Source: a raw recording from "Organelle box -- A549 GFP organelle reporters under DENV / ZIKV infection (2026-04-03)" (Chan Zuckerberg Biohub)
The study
Live human A549 lung adenocarcinoma cells, each well carrying one GFP-tagged organelle marker, were imaged in two uninfected control wells and in wells given Dengue or Zika virus. The collection allows organelle appearance and cell state to be compared across conditions over time.

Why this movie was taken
It is one uninfected control field (well B4) for the RPL36 marker; other fields cover control wells A4 and B4, Dengue well C4 and Zika well D4. Left: GFP-tagged RPL36, a ribosome marker, in grey. Right: label-free phase of the same field, one plane, reconstructed from brightfield. Spinning-disk confocal; 0.352 µm per pixel. There are only 4 frames, at 0, 6, 12 and 18 h after the first; cells can move, divide or detach unseen between them. GFP is a maximum projection that may not span the full cell depth, is reduced in size and shown at gamma 0.7 with fixed contrast; the brightest parts can saturate. Bleaching, drift and focus are uncorrected. No virus was added to this well and no channel reports infection. Fields of one well may overlap and are not independent replicates. The field was not chosen for what it shows and may be uneventful.

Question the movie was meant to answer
Without virus, how do the distribution and brightness of RPL36-GFP, and the cells' number, shape and position, compare across the four time points?

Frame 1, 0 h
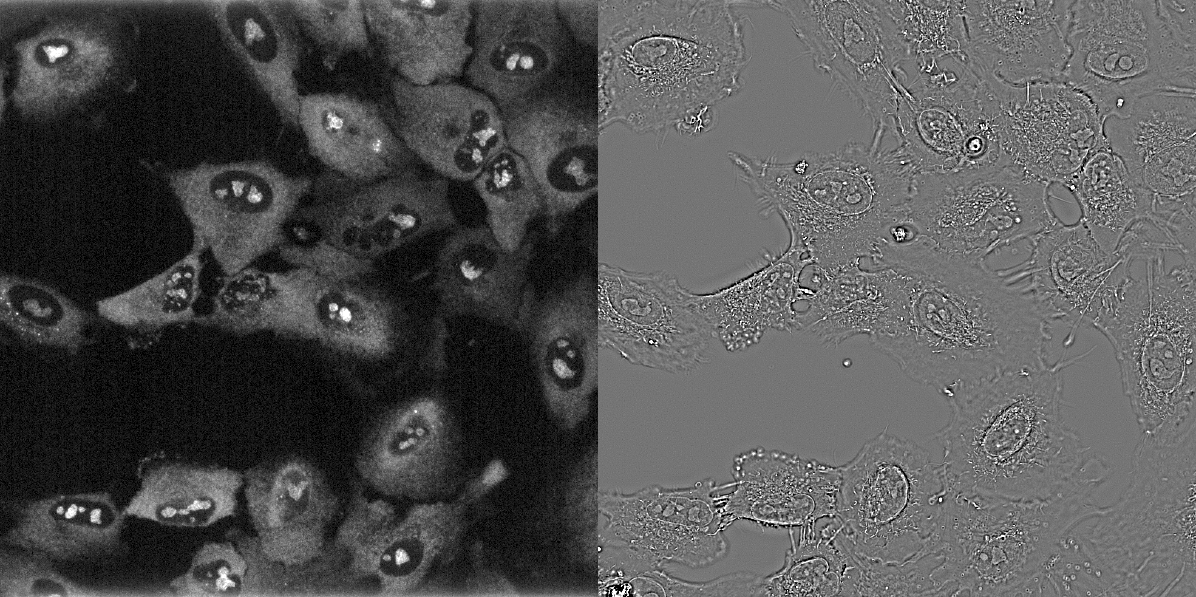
These A549 cells are making ribosomes, and GFP-tagged RPL36, a protein of the large (60S) subunit, marks both ends of the assembly line. From other work, ribosomal proteins are translated in the cytoplasm, imported into the nucleus and joined to new rRNA in nucleoli; pre-60S particles then leave through nuclear pores to mature and translate. The marker fits that route: nucleoli are brightest, the cytoplasm carries a diffuse ribosome-rich haze, and the nucleoplasm is dark in most cells. In HeLa cells, surplus ribosomal proteins are also degraded in the nucleoplasm, which helps keep it dark (PMC1885954). A nucleolar pool that is tagged but not yet assembled would look similar, so brightness alone does not measure ribosome output.

The culture is subconfluent, with flat, spread cells touching neighbours beside open substrate, some extending thin protrusions. Most nuclei hold one to several compact nucleoli, but a few, including two neighbouring cells beside the central gap, have many small RPL36 bodies in a mottled nucleus. Those could be cells recently out of mitosis, stressed cells or irregular nuclei; one frame cannot decide. Right of centre, one nucleus is deeply lobed, and a nearby cell has a row of small dark compartments beside its main nucleus, some holding faint RPL36. These are probably nuclear lobes or micronuclei, present here without virus. Marker level also varies between cells, probably through unequal expression.

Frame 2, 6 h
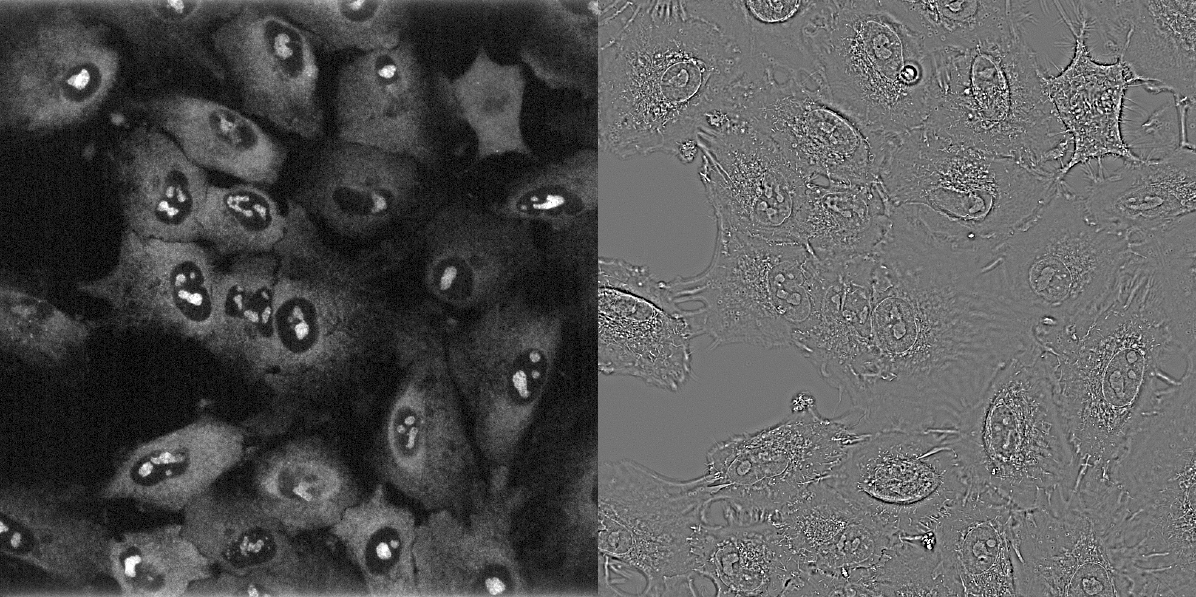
The A549 cells keep the same ribosome-assembly pattern while they spread and rearrange: RPL36 stays concentrated in nucleoli, sparse in nucleoplasm and diffuse in cytoplasm. The central cells now form a more closely packed island with broad lamellae, so less substrate is bare. Migration and spreading explain much of this; division may add to it, but six hours is too long to match every cell.

Where the two mottled nuclei lay, cells now hold fewer, larger nucleoli, one in an indented nucleus. If these are the same cells, their small bodies probably fused, as happens after mitosis in other human cells. That favours recent division over lasting stress, without proving it.

One cell near the upper right lacks bright nucleoli and a clear nuclear boundary; RPL36 fills it almost evenly around a faint dark patch, and its edges are drawn in on thin fibres. It is probably entering mitosis, with nucleoli dispersed, though stress-driven retraction remains possible.

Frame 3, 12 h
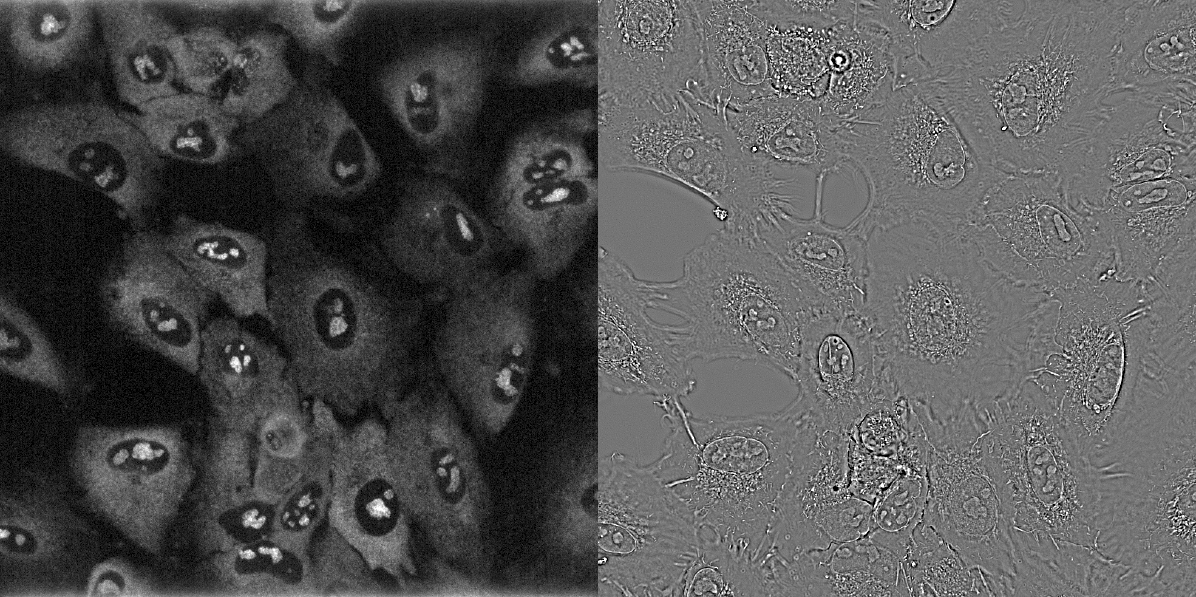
The A549 cells keep their nucleoli intact while they crawl and go on covering substrate. Four cells of the central island can probably be followed by their RPL36 patterns: one keeps a curved chain of nucleoli, another one large body beneath a smaller one. Most of their nuclei have moved apart, one pair from about 40 to 60 µm, as expected of motile epithelial tumour cells. The island has loosened rather than broken up, because thin, RPL36-poor lamellae still span most of the dark spaces, and bare substrate falls from about 8% to 5% of the field. The formerly indented nucleus is rounder but still looks creased, with several compact nucleoli.

Near the top, two adjoining, phase-dense cells have dim, broken-up RPL36 bodies and poorly cleared nuclei. They are probably new daughters rebuilding nucleoli; the brightest spot in one coincides with a refractile body and is not counted as a nucleolus. In the lower cluster, a rounded cell abuts a second phase-dense cell, and both lack bright nucleoli. They could be another recently divided pair, or dying or overlying cells.

The drawn-in cell is no longer recognisable. Of two close nuclei at the right, the lower repeats a neighbour's nucleolar pattern from 6 h in almost the same place, one long body and two small ones, so that nucleus probably did not come from the drawn-in cell. No division was seen.

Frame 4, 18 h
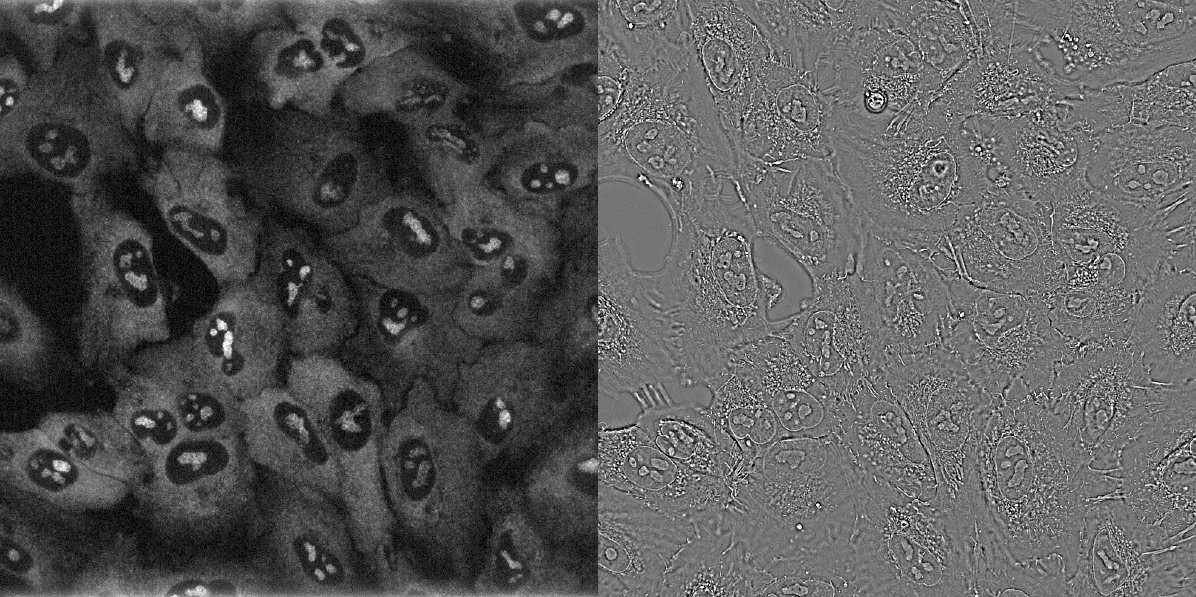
The A549 culture becomes more crowded while its ribosome-assembly pattern persists: RPL36 still marks compact nucleoli in dark nucleoplasm within a diffuse cytoplasmic pool. Nuclei rise from about 29 to 36, and bare substrate shrinks from about 5% to 1% of the field, through division, inward migration, spreading or a mixture. The culture is filling in steadily, although a slit of bare substrate now separates two cells of the former island.

The pair suspected of rebuilding nucleoli is probably now the pair near the top, with cleared nuclei and brighter, compact nucleoli, next to a similar refractile body. That supports recent division. Below and to their right, two neighbouring cells have dim, fragmented RPL36 bodies and may be newer daughters, though both are already flat.

The cell with the curved nucleolar chain keeps it, but the chain is less than half as bright while its cytoplasm is unchanged. Whole-cell bleaching or loss of RPL36 therefore explains this poorly; less nucleolar RPL36, or nucleoli partly outside the imaged depth, is more likely. Near it, two cells have a small extra nuclear body, about 5–7 µm across, holding faint RPL36. In one, the phase outline encloses both parts with a waist between, so a nuclear lobe is likelier than a micronucleus; the other is unresolved. Right of centre, two unusually small nuclei lie beside a normal one, perhaps from unequal division. Lobed nuclei were already present at 0 h, so neither virus nor imaging over these hours need explain them. The rounded lower cell is no longer recognisable, leaving its fate unknown.

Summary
These A549 cells keep making ribosomes while they grow and crawl. In known biology, RPL36 is made in the cytoplasm, joins pre-60S particles in nucleoli and returns to the cytoplasm within large subunits. Its distribution fits that cycle at every time point: bright nucleoli, mostly dark nucleoplasm and a diffuse cytoplasmic pool. Steady-state signal cannot show assembly rate.

At 0 h the culture is subconfluent, and two neighbouring central cells have many small RPL36 bodies. At 6 h the central cells are more closely packed, and a drawn-in cell nearby lacks bright nucleoli, probably because it is entering mitosis; its daughters were not identified. By 12 h the central nuclei have mostly moved apart while lamellae keep covering the substrate, and two phase-dense cells near the top have dim, broken-up nucleoli. By 18 h a pair near there has compact nucleoli and almost no substrate is bare. This sequence probably reflects division followed by nucleolar rebuilding, but no division was caught and the cell matches are tentative.

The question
The movie answers this partly. All four frames show the same distribution: nucleoli brightest, nucleoplasm low, cytoplasm diffuse. Brightness varies widely between cells. Cytoplasmic signal stays nearly level; nucleoli were about a quarter dimmer at 18 h than at 0 h in one set of nuclei, but a separate selection showed no clear change, and other uninfected fields show no consistent trend. Clipping is slight; focus, imaged depth and the mix of young and older cells limit the comparison. Visible nuclei increase from roughly 23 at 0 h to 26, 29 and about 36 at 18 h. Bare substrate falls steadily, from about 21% of the field to 8%, 5% and 1%. Division probably contributes, but inward migration and spreading cannot be separated from it. Other uninfected fields, in this well and another, fill in similarly. Cells stay mostly flat and spread, with a few drawn-in or rounded exceptions at 6 and 12 h. Positions change greatly: central cells pack at 6 h and loosen at 12 h, within a field that only becomes fuller. One field cannot represent all uninfected cells.

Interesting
1. Many small RPL36 bodies at 0 h give way to fewer, larger ones at 6 h in the same area, perhaps by nucleolar fusion, which follows mitosis in HeLa cells and takes hours (PMC6879204). Confidence is moderate to low, since identity is uncertain. Imaging every 5–10 minutes with a chromatin marker would test it.

2. Lobed nuclei or small extra nuclear bodies, some with faint RPL36, appear at 0 h and again at 18 h. One at 18 h shares a waisted outline with its main nucleus, favouring a lobe; others could be micronuclei that trapped rDNA-bearing chromosomes. They occur here without virus, so alone they would not mark infection. Confidence is moderate that they are nuclear, low on which kind. Z-stacks with lamin and fibrillarin staining and rDNA FISH would distinguish these.

3. A lower-cluster cell has a poorly cleared nucleus at 0 h, and a similar one lies nearby at 6 h. If it is the same cell, this outlasts a normal mitosis and could mean nucleoplasmic RPL36 retention, for example from stressed assembly or slowed export. The strong phase rim suggests a raised, thick cell, so cytoplasm projected over the nucleus is at least as likely. Confidence is low. Single-plane confocal sections, then pre-rRNA FISH, would test it.

